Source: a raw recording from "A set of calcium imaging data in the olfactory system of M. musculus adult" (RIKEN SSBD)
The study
The authors use in vivo two-photon GCaMP imaging in adult mice to compare activity during nasal airflow and during odors, in sensory neuron cell bodies, their axon terminals in glomeruli, and mitral/tufted (M/T) cells.

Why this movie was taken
It is one trial (field anterior4, trial 4, airflow rate 50, probably mL/min) of a series repeating several airflow rates, including 200 and 300, in the same field, so that rates and trials can be compared. M/T cell dendrites in olfactory bulb glomeruli express GCaMP (variant not recorded; brighter when calcium rises). Both panels show the same 509 x 509 µm field, 1.99 µm per pixel. Left: fluorescence in gray, fixed contrast, lightly smoothed. Right: dF/F against the 0-9 s mean, 4 µm blur: black no change, red +30%, yellow +80%, white +150% or more, blue -25%, cyan -50%. 104 frames, 0.429 s apart, 3-frame running mean, 0.0 to 44.2 s of a 45 s recording. Airflow times are not recorded; onset near 13 s is only inferred from other sampled trials, and the end is unknown. There is no motion or bleaching correction, detector offset is not subtracted, and single sniffs are not resolved; fast flicker or banding may be aliasing.

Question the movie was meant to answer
Does calcium in M/T cell dendrites change during nasal airflow at this rate, and if so, when, where and in which direction?

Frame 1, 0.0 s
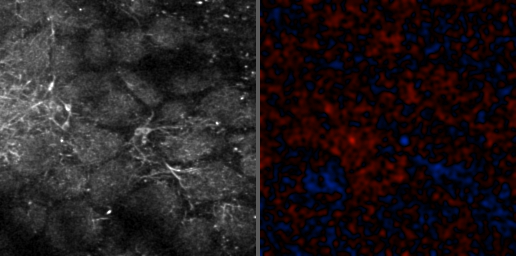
Mitral and tufted (M/T) cells send apical dendrites into olfactory bulb glomeruli, and their tufts fill the rounded patches of neuropil here, many roughly 70-100 µm across, with dimmer gaps between them. A few brighter cells with branching processes lie at glomerular borders; they are probably superficial tufted cells. From other work, each glomerulus collects axons of sensory neurons sharing one odorant receptor. These axons release glutamate onto M/T dendrites, while periglomerular and short-axon cells supply inhibition. Some sensory neurons also respond to mechanical pressure, so airflow without added odor could excite certain glomeruli, and lateral inhibition could quiet others. GCaMP reports the resulting dendritic calcium, so the trial can reveal rises, falls or no change, glomerulus by glomerulus.

The network is now in its pre-airflow resting state, if onset near 13 s holds. Calcium stays close to the 0-9 s mean across the field, with mostly fine-grained noise. Slight coherent departures exist: one glomerulus-sized patch and the neuropil beside a bright branching dendrite sit a little below their mean, while a central group sits slightly above. These probably reflect spontaneous or breathing-driven fluctuation, though small tissue shifts could contribute around bright processes. No glomerulus is strongly activated.

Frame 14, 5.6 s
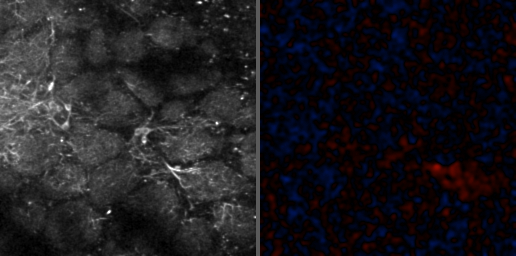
Individual glomeruli are changing their calcium on their own schedules before the inferred airflow onset. In the glomerulus entered by the bright branching dendrite, M/T tuft calcium falls modestly below its mean at about 1 s, recovers after 2.6 s, and is above the mean from 3.9 s through now. The glomerulus just beyond it dips and recovers with it, more weakly, so these two may share some input or inhibition. The dendrite's branch point joins the current rise, so calcium increases in the trunk as well as the tuft, probably because that cell and others sharing the glomerulus receive common excitation. A more distant glomerulus, low at the start, peaks earlier, near 3.9 s, and has since returned to about its mean, while most others barely change.

This glomerulus-by-glomerulus timing makes tissue movement a weaker explanation than the first note allowed. Spontaneous bursting of tufted cells, known in bulb slices (PMC8664379), could drive it; slow beating from undersampled sniff responses remains possible. Later airflow effects must exceed this ongoing activity, especially here.

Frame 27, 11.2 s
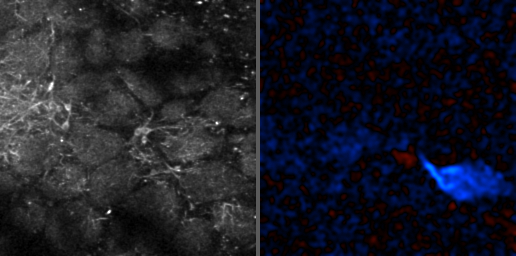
The M/T cells of the glomerulus entered by the bright branching dendrite switch together from raised to low calcium. Their rise lasts through 7.3 s, then calcium drops below the mean by 8.6 s, deepens until about 10.3 s and stays low. Trunk, branches and tuft fall together, most strongly in the thick processes, where GCaMP visibly dims while their outline stays in place. Nearby glomeruli hold steady, so a focus shift is unlikely. The dendrite's earlier brightness therefore probably reflected ongoing activity as well as GCaMP content, and this fall looks like that activity stopping, with calcium then being cleared. Lost excitatory drive or periglomerular inhibition could end it; calcium imaging cannot separate them.

Other glomeruli change more weakly and on their own schedules: a distant one dips around 8.6-9.4 s and largely recovers, while an adjacent one rises slightly from 7.3 s and fades by 11.2 s. The main fall precedes the inferred airflow onset, so it is probably spontaneous, unless that onset is wrong.

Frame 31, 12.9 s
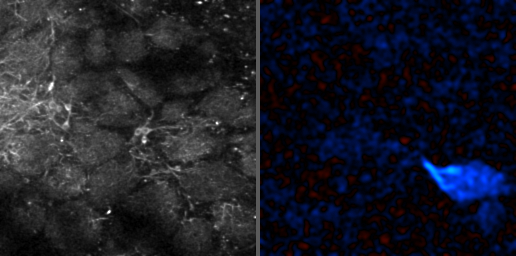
The M/T cells of the silenced glomerulus stay quiet. Calcium in the trunk, main branches and tuft remains well below the mean, deepening slightly until about 12.4 s and then levelling off. After the faster fall at 8-10 s, this plateau suggests that most of the earlier calcium has been cleared and firing has not resumed, through sustained inhibition, missing excitatory drive or an intrinsic pause between bursts. The thick processes still show the largest fractional loss, probably because they are less diluted by out-of-focus neuropil than the fine tuft.

The glomerulus just beyond it, with its own bright branched processes, begins a weaker dip around 12.4 s that is clearer now. Lateral inhibition or another spontaneous fluctuation could explain this. The small raised patch beside the trunk fades after 11.6 s, while the more distant low glomerulus drifts back toward its mean.

No glomerulus has switched on, so any airflow response is not yet visible; the new dip is too close to the inferred onset to assign.

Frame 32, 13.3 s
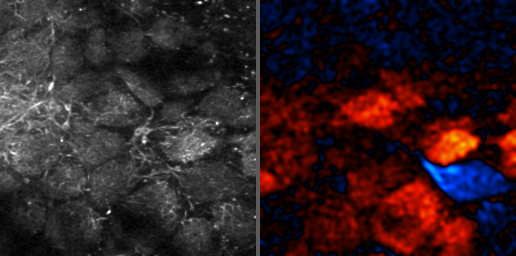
M/T cells of several glomeruli now switch on almost together, the first activation shared across the field. Calcium rises within one frame step, most strongly (roughly +50-70%) in the glomerulus bordering the silenced one, and by less in others nearer the centre, below it and at the field edges; a whole group of glomeruli at one end of the field barely changes. Earlier fluctuations were local, so this synchrony suggests a common input, probably sensory axons driven as airflow begins, which fits the inferred onset. Mechanical sensitivity, trace odorants or an altered breath could each supply it. Because frames are averaged in threes, the real jump may be slightly later and larger.

The silenced glomerulus stays below its mean in trunk and tuft, sharply bounded against its active neighbour, which argues against movement or focus shift. Its tuft lifts only slightly, from about -20% to -15%, so its M/T cells are at most weakly recruited so far, through weak input or persisting inhibition. Its fall began seconds earlier, so airflow did not cause it.

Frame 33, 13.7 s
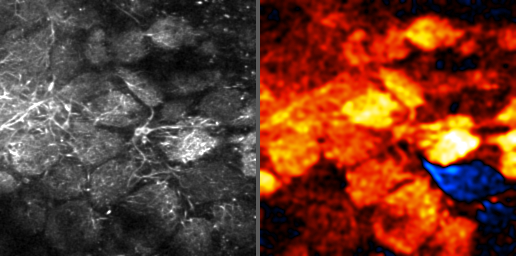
M/T cells across most of the field are now strongly activated, so the drive that began at 13.3 s reaches far more glomeruli than it first appeared. The glomerulus bordering the silenced one climbs to about +150%, a central one to roughly +100%, and the thick processes and neuropil of the large dendritic cluster rise with them. The bright branching cell next to the leading glomerulus also brightens, so calcium rises in its processes as well as in the tufts. Graded amplitudes probably reflect how strongly each receptor's sensory axons are driven.

The glomeruli I described as barely responding have now joined, one reaching about +80%. Their delay may come from line-by-line scanning across the onset, so it is not good evidence of slower biology.

The silenced glomerulus stays below its mean, but its tuft has now regained about half of what it had lost before onset, from about -20% to -10%. Some of this is probably out-of-focus light from its bright neighbours; a weak response of its own M/T cells, set on top of the earlier fall, is also plausible. The small patch beyond it stays slightly low, and some other glomeruli respond only weakly.

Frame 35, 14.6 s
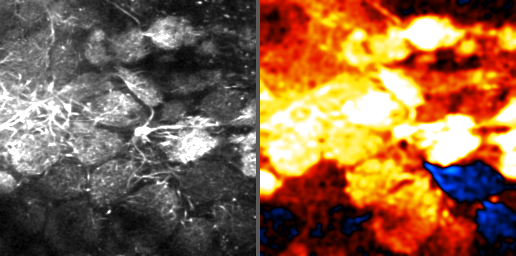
M/T cells now split into two populations: most glomeruli already activated climb further, while a minority lose calcium. The leading glomerulus, the central ones, the distant one that joined late and much of the large dendritic cluster reach or pass +150%, where the scale no longer separates them. The branching cell beside the leading glomerulus brightens in its body and processes, so calcium has risen throughout the visible cell, probably through firing. A climb lasting over a second suggests continuing sensory drive, with GCaMP summing successive bursts, though frame averaging stretches it slightly.

At the field edge below the large cluster, a group of weakly responding glomeruli falls back, parts dipping below their mean. The patch beyond the silenced glomerulus deepens and widens, and a moderately active neighbour peaks near 14.2 s and then slips. The silenced glomerulus follows the same early course at a lower level: its tuft lifts to about -7% at 14.2 s, then sinks again while its neighbours still climb. Scattered light should follow the neighbours, so this early peak favours a brief, weak excitation of its own M/T cells, although scatter probably adds to it. Losses growing as neighbours strengthen favour lateral inhibition recruited by the active glomeruli, though fading input is possible.

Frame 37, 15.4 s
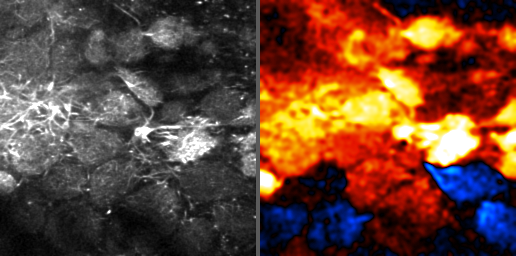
M/T cells in most activated glomeruli are now losing calcium, so the shared response is transient. The fall is modest at 15.0 s and steeper by 15.4 s: the large dendritic cluster drops from around +150% to roughly +80-100%, and the glomeruli below it from about +80% to +30%. Firing has probably slackened enough for clearance to exceed calcium entry, through sensory adaptation, feedback inhibition, breathing phase or the end of airflow. The leading glomerulus, its branching cell and a small glomerulus at the opposite field edge remain highest, near or above +150%. Even so, the two tufts have already lost about a sixth of their peak elevation in the raw GCaMP signal, and the branching cell's body is only just turning. Decline thus begins almost everywhere together but at different speeds, which makes stronger or slower-fading drive plausible in the slow ones.

Suppression meanwhile spreads and consolidates. Two neighbouring glomeruli below the cluster now lie below their means as distinct rounded units, and the patch beyond the silenced glomerulus deepens. These losses continue as excitation wanes, weakening my earlier argument for lateral inhibition; outlasting inhibition, lost input or less scattered light from active neighbours could contribute.

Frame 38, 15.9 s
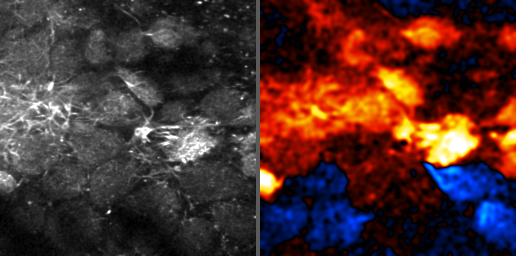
M/T cells across most of the activated field keep losing calcium, and the leading glomerulus's own decline steepens. Its branching cell's body falls from at least +150% to roughly +100%, and the saturated part of its tuft shrinks, although the core is still strongly raised. The large dendritic cluster falls to roughly +40-60% and the weaker glomeruli below it to about +10-20%. Weak responders lose about two thirds of their remaining elevation in this step, the cluster about two fifths and the leading glomerulus roughly a quarter. One shared rate of calcium clearance would not give such different losses, so sensory drive or firing is probably fading sooner in weakly driven glomeruli and persisting longer in strongly driven ones.

Clearance alone should stop near the resting level, yet a third glomerulus below the cluster crosses from near its mean to below it, joining the two already suppressed. Its M/T cells have probably lost ongoing activity, through outlasting inhibition or withdrawn input; its sharp border with a still slightly raised neighbour favours a glomerulus-specific cause over scattered light. The silenced glomerulus and the patch beyond stay low, little changed.

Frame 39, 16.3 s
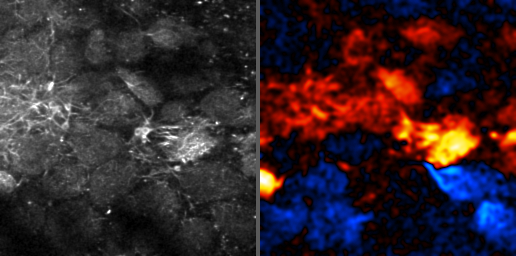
M/T cells keep clearing calcium across the activated field, and weak responders now end up below their resting mean. The leading glomerulus falls to roughly +80-100% and the elongated central glomerulus to about +40%. In the large dendritic cluster the neuropil drops to about +20-30%, while one thick process stays near +50%, probably because it is less diluted by out-of-focus tissue, or because a thick dendrite clears calcium more slowly. The small glomerulus at the opposite field edge declines too, but loses only about a sixth of its elevation in this step, against a third in the leading glomerulus and half or more in the central ones. GCaMP and calcium clearance cannot be this slow in one glomerulus alone, so its M/T cells are probably still driven by an input that fades slowly.

The glomerulus just below the cluster, another above it and one beyond the central glomerulus slip slightly below their means. With these scattered losses added to the older suppressed group, a broad post-response reduction of ongoing activity is plausible, through lasting inhibition or weaker sensory input; reduced scattered light could contribute. The silenced glomerulus and the patch beyond remain lowest, essentially unchanged.

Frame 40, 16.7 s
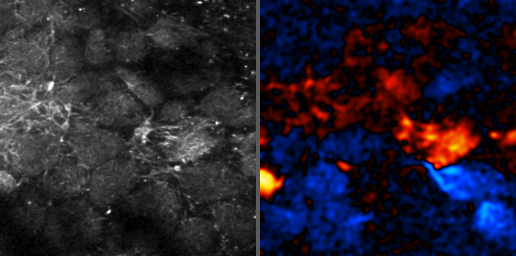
M/T cells in the leading, central and clustered glomeruli keep clearing calcium, the leading one losing about half of its remaining elevation in this step and the central and clustered ones about two thirds. The leading tuft falls to about +35-55%, the central glomerulus to +10-20%, and most cluster neuropil to about +5-15%. These rates are converging, as expected if firing has now largely stopped in them all and clearance remains. The cluster's thick process falls to about +30%, losing a similar fraction to its surroundings, so slower clearance there, as I suggested, looks less likely than less dilution. The small edge glomerulus loses only about a fifth and is now the strongest, so a slowly fading drive remains the best explanation.

A shallow fall below the mean now spreads to glomeruli beyond the cluster and deepens just below it. It also crosses dim gaps between glomeruli, so reduced background neuropil activity, less scattered light or bleaching could contribute alongside inhibition. The silenced glomerulus and the patch beyond remain distinctly lower and nearly unchanged, so their deeper loss still needs a local cause.

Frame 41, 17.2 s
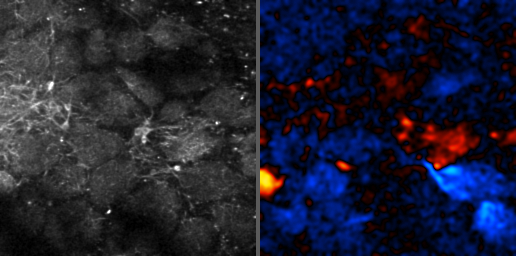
M/T cells in the leading glomerulus are nearing the end of their transient, with calcium falling to about +15-25% across the tuft. The branching cell's body and thick processes lag slightly and now match or exceed the tuft at roughly +25-30%; slower clearance from thicker compartments could explain this, though less dilution by neuropil remains possible. The central glomerulus is close to its mean, and only patches of the large cluster remain above theirs.

The small edge glomerulus keeps falling at about a fifth of its elevation per frame step, to roughly +65-90%, so its response is prolonged rather than sustained, probably through continuing but fading input. A tiny elongated structure at a border below the cluster behaves differently again: it had fallen to about +20% by 15.9 s and has since risen to about +50%. This is probably one neuron's body or process firing anew, late and on its own, as its surroundings quieten.

Shallow losses now occupy much of the recovered field, including dim gaps, so a general background fall remains plausible. The silenced glomerulus and the patch beyond are essentially unchanged: the neighbour's recovery has not released them, which weakens ongoing lateral inhibition from it as the sole cause.

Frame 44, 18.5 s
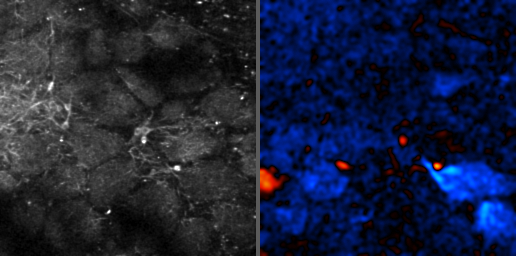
M/T cells in the main activated glomeruli have essentially finished their transient. Calcium in the leading tuft falls from about +25% to near its mean, with most of the loss by 18.0 s, and the central glomerulus and large cluster fade into a slightly depressed background. The small edge glomerulus continues its slow decline, to about +30-45%, as its drive or firing weakens.

A few border cells rise anew as the glomeruli quieten. A soma-sized spot at the entry to the silenced glomerulus climbs from about +45% at 16.7 s to +70% at 18.0-18.5 s, beside a trunk still below its mean. A compact spot in the branching cell near the leading glomerulus turns up again after 17.6 s, from about +25% to +35%, while surrounding processes recover. The elongated structure below the cluster peaks near 17.6 s and begins to fall. Their separate timing points to individual juxtaglomerular neurons, probably tufted cells, firing late or released from inhibition; small shifts of such bright structures are less likely, since the surrounding image stays in place.

The silenced glomerulus and the patch beyond remain low, perhaps slightly deeper. Their neighbour's recovery again brings no release, favouring missing input, an intrinsic pause or inhibition from elsewhere.

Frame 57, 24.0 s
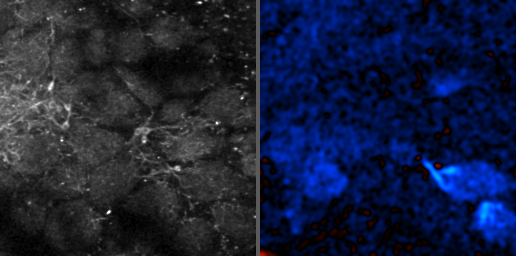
M/T cells in the small edge glomerulus finally finish their response, so excitation visible since the inferred airflow onset is almost gone. Their calcium falls from about +40% to near the mean by about 22-23 s. This takes several seconds, whereas the leading glomerulus halved in about one frame step, so GCaMP clearance is unlikely to set the pace; slowly fading sensory drive or firing is more plausible.

The border cells recover too, with small relapses. The spot entering the silenced glomerulus and the elongated structure below the cluster drop mostly by 20.2 s and reach their means by about 21 s; the entry spot then rises weakly again, to about +17% now. The branching cell's spot flares briefly to about +20% near 22 s before fading. The bright spots dim in place, supporting calcium loss over movement, and these repeats suggest spontaneous firing of single cells.

Low calcium outlasts all this. The silenced trunk and tuft, the patch beyond, the rounded glomerulus below the cluster and a small glomerulus beyond the central one, which had risen earlier, remain clearly depressed, with no rebound. Scattered light, which I suggested earlier, cannot explain these sharply bounded losses beside neighbours near baseline. Withdrawn input or lasting inhibition fits better; bleaching could still contribute to the diffuse decline.

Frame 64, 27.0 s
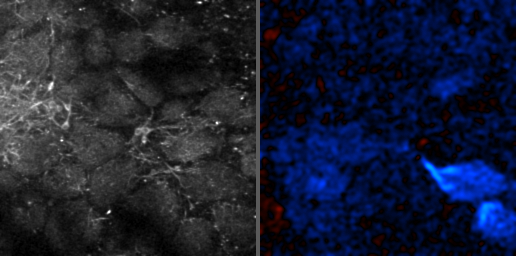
M/T cells across much of the field are regaining resting calcium, while the silenced glomerulus and the patch beyond stay low. The diffuse depression lightens from about 25 s, most clearly above and within the upper part of the large dendritic cluster. Bleaching does not reverse, so the recovering part of this decline, for which I had left bleaching open, more likely reflects returning activity or input, although background changes could contribute.

The rounded glomerulus below the cluster stays clearly low through 26.2 s, then lifts slightly by 27.0 s, from about -16% to -13%; this is little more than the diffuse lightening around it, so its suppression is prolonged and only marginally eased. A neighbour at the field edge rises from 24.9 s to about +10% near 26 s and is fading now. A small patch at the same edge but above the cluster also rises, to about +6-7%. These weak, separate rises suggest spontaneous activity returning locally rather than a new shared drive.

The soma-sized spot entering the silenced glomerulus, after peaking again at about +20% near 24.5 s, dims in place, so that cell has probably quieted too. Persistent depression around it, while others recover, favours locally missing input, local inhibition or an intrinsic pause over a field-wide cause.

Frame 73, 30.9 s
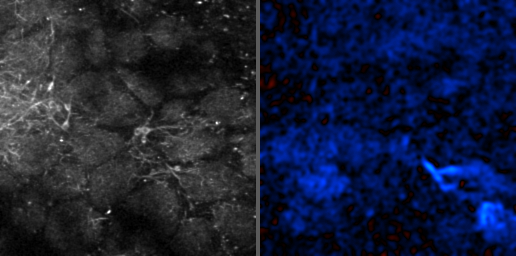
The M/T tuft of the silenced glomerulus begins to regain calcium, while its thick branching dendrite recovers less. The fine neuropil lightens gradually from about 28.3 s, regaining roughly two fifths of its lost GCaMP signal, and by 30.9 s parts of it approach their mean; the trunk and main branches regain about a fifth, only returning to their level of 24 s, and stand out as a low, forked process. They had fallen together, so this split suggests that other M/T cells sharing the glomerulus, or fine dendrites locally, are regaining input while the cell or cells owning the thick processes stay mostly quiet. A complete, lasting loss of sensory drive now looks less likely; an intrinsic pause or cell-specific inhibition fits the dendrite better, though the difference is modest.

The patch beyond stays low, lightening only slightly. A small patch at the field edge above the cluster peaks at about +14% near 28-29 s and fades, along with weaker rises in the cluster's outer part and in the lower edge glomerulus, so local spontaneous activity comes and goes here. The rounded glomerulus below the cluster sinks again from about 29-30 s and the diffuse depression returns over the upper field, so the recovery I described at 27.0 s was partial and temporary.

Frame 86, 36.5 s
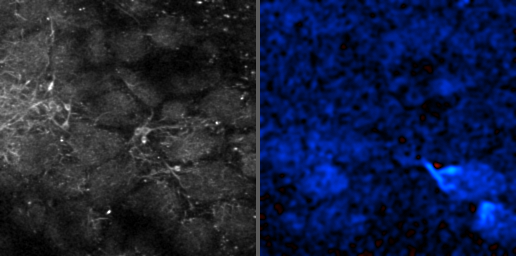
The M/T tuft of the silenced glomerulus loses calcium again, so the recovery I described at 30.9 s did not last. Its fine neuropil stays partly recovered through about 33.5 s, then falls from 34.8 s until the low signal fills the spaces between the branches. The thick dendrite stays low throughout, so tuft and trunk now look more alike. The tuft can thus regain and lose calcium without the trunk visibly following, which suggests weak, intermittent input to other cells or fine branches there, while the thick-process cell stays in an unusually long pause or remains inhibited.

The soma-sized spot at its entry rises slightly from 34.8 s; weak renewed firing is possible, but so is a small shift of this bright structure.

The patch beyond and the rounded glomerulus below the cluster stay depressed. The large cluster's remaining slightly raised patches fade into the diffuse low background, consistent with reduced ongoing activity, with bleaching possibly adding to it. No glomerulus shows a new activation.

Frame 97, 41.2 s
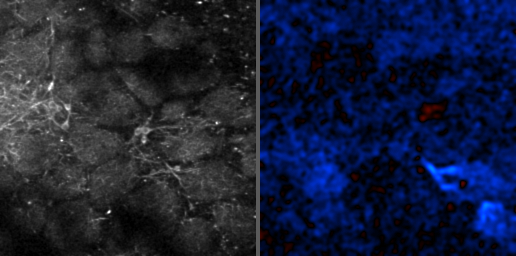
M/T cells of one small glomerulus, next to the leading one on the side away from the silenced glomerulus, slowly raise calcium from about the mean at 37.3 s to a little under +10% now. The rise is confined and far weaker than the airflow response, so spontaneous firing or locally returning input is the likeliest source. The diffuse depression also lifts from about 38.2 s above and within the upper large cluster, the same region as near 27 s. Its return argues again that lost activity, not bleaching alone, produced it.

In the silenced glomerulus the fine tuft partly regains calcium from about 38.2 s while the forked dendrite stays low, repeating the split at 30.9 s and strengthening the case for separate control of the two. Its entry spot and the branching cell's bright spot dim around 38 s, and small flecks appear beside the fork, so a slight focus shift could contribute.

The patch beyond and the rounded glomerulus below the cluster remain suppressed.

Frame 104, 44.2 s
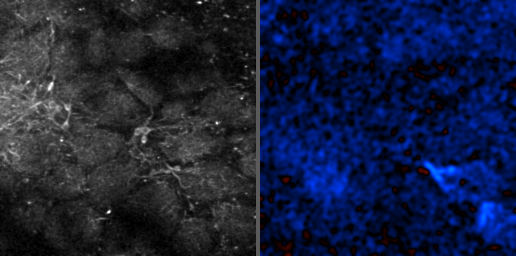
M/T cells of the rounded glomerulus below the cluster briefly regain calcium, then lose it again. The glomerulus blends into its surroundings from about 42.1 to 43.3 s and returns as a distinct low patch by 44.2 s. As at 27.0 s, its low state is interrupted, so input or firing there probably waxes and wanes, though slow beating from undersampled breathing could mimic this. The small glomerulus beside the leading one stays raised through about 42.9 s and is back near its mean now, as expected of a spontaneous episode.

The forked dendrite stays low to the end, more than 30 s after its fall began, with the patch beyond it also low; neither recovers within the trial.

Overall, most glomeruli were strongly but transiently excited at the inferred airflow onset, a few lost calcium, and a mild depression followed. Because the deepest loss preceded that onset, only comparison across trials can show which decreases airflow causes.

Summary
Mitral and tufted (M/T) cell tufts collect sensory-axon input within glomeruli, where local inhibitory cells also act, and GCaMP reports the resulting calcium. Before the inferred airflow onset, most glomeruli stayed near their mean. One, entered by a thick forked dendrite, held raised calcium from 3.9 to 7.3 s, then fell below its mean from 8.6 s. At 13.3 s many glomeruli began rising almost together; by 13.7-14.6 s several reached or passed +150%, and activated dendrites brightened with them. Even the low glomerulus's tuft lifted briefly, from about -20% to -7% at 14.2 s, part of it probably scattered light. Calcium fell from 15.0 s, fastest in weak responders, and most responses were over by 17-18.5 s, probably as drive and firing faded. One small edge glomerulus declined more slowly, to about 22-23 s, and a few single cells at glomerular borders rose again at 16-18.5 s. A few glomeruli lost calcium as others peaked or recovered, and a shallow, fluctuating depression followed to 44.2 s, with bleaching possibly contributing. The forked dendrite and a patch beyond it stayed low, while the fine tuft around the dendrite partly recovered at times.

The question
This movie answers it partly. Dendritic calcium clearly changes, mainly as a strong, brief increase in most glomeruli across the field, from 13.3 s (frames 13.3-14.6 s), decaying by about 18.5 s except at the small edge glomerulus. A minority decrease, notably the patch beyond the silenced glomerulus (from 14.6 s) and the rounded glomerulus below the large cluster (from 15.9 s, after a small rise), both still low at 44.2 s. The silenced glomerulus fell before the inferred onset and does not count as an airflow response. Three other trials at this rate in the same field support this: the rise came at the same time, and both the patch (-12 to -16%) and the rounded glomerulus (-9 to -17%) fell each time, though both mostly recovered more there. In one trial each at rates 200 and 300 the main response started alike but kept a plateau until it dropped at about 23-25 s, so airflow probably lasts until then and the rate-50 response fades while it continues. Stimulus times are still inferred, and trace odor or a changed breath remains possible.

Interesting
1. The forked dendrite lost calcium at 8.6-10.3 s and stayed low for over 30 s, its glomerulus at most weakly recruited while its neighbour peaked. In other rate-50 trials it fell after onset once and rose twice, so its state varies between trials. This could mean a long intrinsic pause or cell-specific inhibition. The fall is clear; the 0-9 s baseline includes earlier activity, exaggerating its depth, and the later split from its tuft is modest. Test: longer baselines, single-cell recording, local GABA receptor block.

2. The small edge glomerulus lost only about a fifth of its elevation per frame step while the leading one came to lose half. The slow decay recurred in other rate-50 trials, so it is secure; its cause is not. Its sensory drive may adapt more slowly. Single border cells rose again as glomeruli quietened, also in other rate-50 trials, perhaps released from inhibition. Test: image axon terminals and M/T dendrites together at timed airflow offsets.

3. The rounded glomerulus and the patch fell below their means as excitation waned. In odor responses elsewhere, M/T calcium suppression nearly always came with less glutamate input (PMC8059884), which favours withdrawn input over outlasting inhibition, without proving it here. Test: repeat trials without airflow, recording respiration, with glutamate imaging.

